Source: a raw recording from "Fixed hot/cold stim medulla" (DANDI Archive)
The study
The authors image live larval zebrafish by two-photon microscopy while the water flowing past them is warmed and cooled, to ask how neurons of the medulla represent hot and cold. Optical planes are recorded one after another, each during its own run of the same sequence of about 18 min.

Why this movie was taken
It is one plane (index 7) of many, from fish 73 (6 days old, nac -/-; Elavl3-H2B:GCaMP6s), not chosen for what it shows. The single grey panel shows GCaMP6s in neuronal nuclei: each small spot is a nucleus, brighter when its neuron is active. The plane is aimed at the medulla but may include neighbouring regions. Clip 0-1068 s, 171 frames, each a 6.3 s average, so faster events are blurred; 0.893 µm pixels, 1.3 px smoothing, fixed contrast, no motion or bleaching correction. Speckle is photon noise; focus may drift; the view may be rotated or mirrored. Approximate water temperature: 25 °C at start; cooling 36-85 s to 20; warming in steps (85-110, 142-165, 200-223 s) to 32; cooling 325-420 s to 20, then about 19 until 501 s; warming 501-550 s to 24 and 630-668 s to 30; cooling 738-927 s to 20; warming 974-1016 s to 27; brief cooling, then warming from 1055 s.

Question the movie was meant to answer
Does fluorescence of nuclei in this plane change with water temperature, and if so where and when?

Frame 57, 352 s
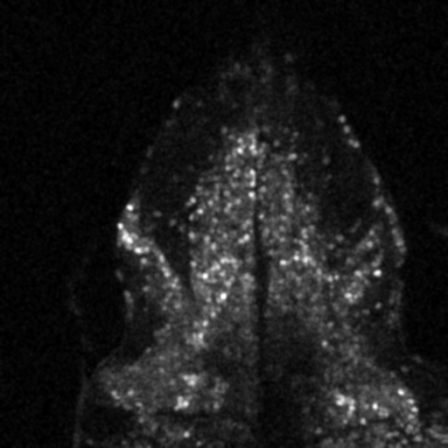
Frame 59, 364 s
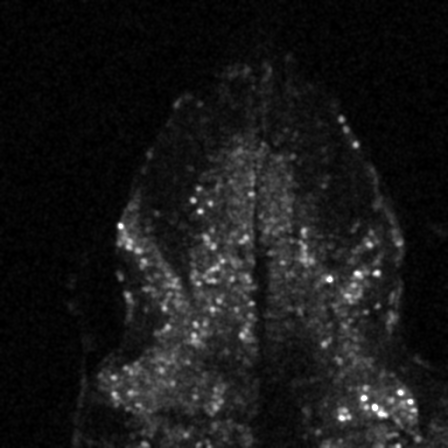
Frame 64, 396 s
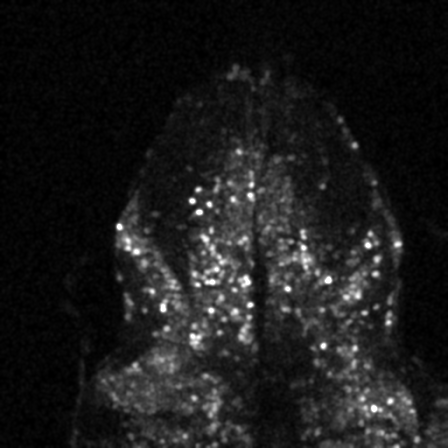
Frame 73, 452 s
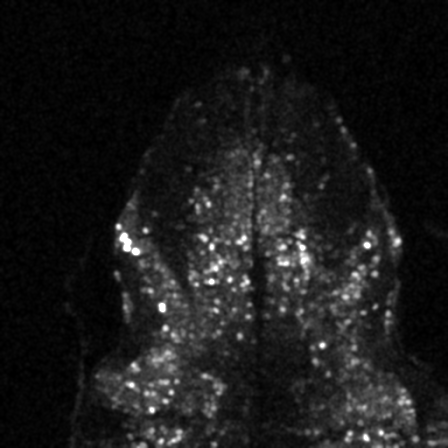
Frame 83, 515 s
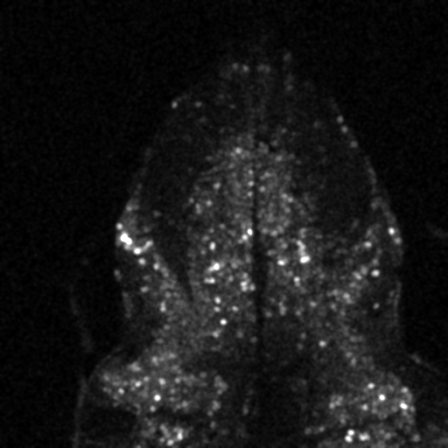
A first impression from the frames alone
Candidate cooling-rate neurons that switch off when the temperature stops falling. Seen: the medial cell is bright during both later coolings, fades after each ends (from 427 and 942 s), and is silent at 848 s between two bright periods. Three outer-edge neurons dip and return similarly. Neighbouring planes had a pause in cooling at about 815-875 s. Inference: the dip in mid-cooling is hard to explain by absolute cold, and displacement changed little then. They contrast with the core that persists in steady cold, suggesting parallel rate and level signals in one plane.

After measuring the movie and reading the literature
Hindbrain neurons that fire while water is cooling
In larval zebrafish, a few hindbrain neurons are active while the water gets colder, fall nearly silent when cooling slows at about 25 °C, return when it speeds up again, and stop in steady cold, so they seem to report recent cooling that they then adapt to.

Limits first. This run's own detailed temperature log, true depth and behaviour could not be tested, and a pure cooling-rate model failed when trained on early data (medial cell R2 0.18). The raw projection is a single plane, with 6.3-s averaging and display clipping. Averaging hides fast events but cannot make a dip lasting about five frames; clipping only flattens peaks. A depth shift of the plane could mimic a dip and was tested only indirectly.

Seen: one hindbrain nucleus is silent in warm water, rises during the second cooling, falls within tens of seconds when cooling ends, and stays silent in the coldest steady water. In the last cooling it is on (0.85), drops to 0.20 at 845-872 s, returns (0.68) and is lost again. Near 25 °C it gives 1.06 while falling, 0.20 in the pause, and about zero on a hold, so absolute cold does not explain it.

The brain shifts with water temperature. At the same in-plane position the cell is fully on at 364-383 s and off at 848-854 s, and 42 of 43 strict cells in fish 73 show this. After regressing out displacement, 51 of 70 strict cells in six movies keep the dip and 19 do not. A depth proxy puts the pause between the flanking 'on' periods and not at an extreme.

To avoid choosing cells by the dip, I chose transient cells before 735 s. Only 104 of 388 responded on both sides of the pause; 72 of those dipped and 1 did the opposite. Sustained cells dipped in 52 of 143. The dip is thus real, commoner in transient cells, and not exclusive to them. The three outer-edge cells are weaker: two dip partly, one is largely sustained.

The pause is listed for the other five movies but not this one. One displacement axis shows it here and the other does not; dip minima fall at the same median time as in plane 8, where two adjacent nuclei near the same place repeat the pattern.

Inferred: cooling drives these cells and they adapt in tens of seconds. For the medial cell a cold-gated adapting response predicts the later half (0.70) better than rate (0.18) or level (-0.07), although the two dynamic models tie in fold cross-validation (0.79, 0.80). Over all transient cells neither dynamic model wins clearly. Persistence spreads widely, so two parallel rate and level channels are not shown.

Nearest opened paper: mouse cortex cool-transient and cool-sustained neurons (PMC9946826). What is left is a zebrafish hindbrain example under slow cooling. A starting-temperature effect is seen mainly in fish 91 (14 of 17) and not most of fish 73 (11 of 43).

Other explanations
Pure absolute cold or a temperature band: rejected for the medial cell (fitted R2 0.12, held out -0.40 and -0.07). <3%.
Pure cooling-rate signal, without adaptation or cold gating: disfavoured for the medial cell, though a leaky derivative and adapting temperature are the same filter. About 20%.
Depth excursion: displacement follows temperature and explains R2 0.54 of the medial cell. After regressing it out, a dip above 0.1 remains in 51 of 70 strict cells, so 19 of 70 are not secure, including 5 of 11 in main. Depth proxy: similarity to plane 8 is 0.422 before, 0.385 in the pause and 0.374 after, when the cell is on again, so the pause is not an extreme in depth. Own-plane similarity does peak in the pause (0.765 v 0.704 and 0.712), perhaps because fewer cells are active. The planes are sequential and no true depth stack exists. About 5%.
No pause in this run: the listing is steady cooling 738-927 s. y-displacement pauses (-1.93, +0.38, -1.99 px/100 s), x does not (1.97, 1.61, 1.65). Dip minima have the same median time (861 s) in main and plane 8, where the pause is listed. Pause in this run about 85% likely, own log not available.
Swimming or arousal evoked by cooling: no behaviour in the files, cannot be tested, about 10%.

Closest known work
PMC9946826 (opened at passages) is nearest: mouse cortex has cool-transient and cool-sustained neurons; transient ones are not driven by slow onsets, and cooling is coded as relative change. Same: transient and sustained cooling responses. Differs: mouse cortex and 2-s steps (slow onset there about 1 °C/s; here about 0.1 °C/s).
PMC10624821 (opened at passages): Drosophila thermosensory projection and lateral horn neurons track rate of change in either direction, independent of absolute temperature; targets need >0.2 °C/s. Differs: insect, both directions, faster.
PMC10572325 (abstract only): fly larval cold nociceptors burst during a fast temperature drop.
Larval zebrafish heat-circuit work with fast/slow ON and OFF cells is recalled, not found and not tested.
Left as new: the animal, the brain region, and responses to slow cooling. No new principle.

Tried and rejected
Absolute level or band-pass tuning: rejected for the medial cell. Pure rate from early data: failed for the medial cell (0.18). Displacement and depth proxy: do not explain the medial cell, but 19 of 70 strict cells are not secure. Noise: 1 opposite event in 104 against 72 dips. Outer trio as equals of the medial cell: rejected. Displacement as a thermometer for this run: one axis yes, one no. My earlier wording that plane 8 settles the pause question is withdrawn: it supports it independently, in a different run and perhaps different cells.

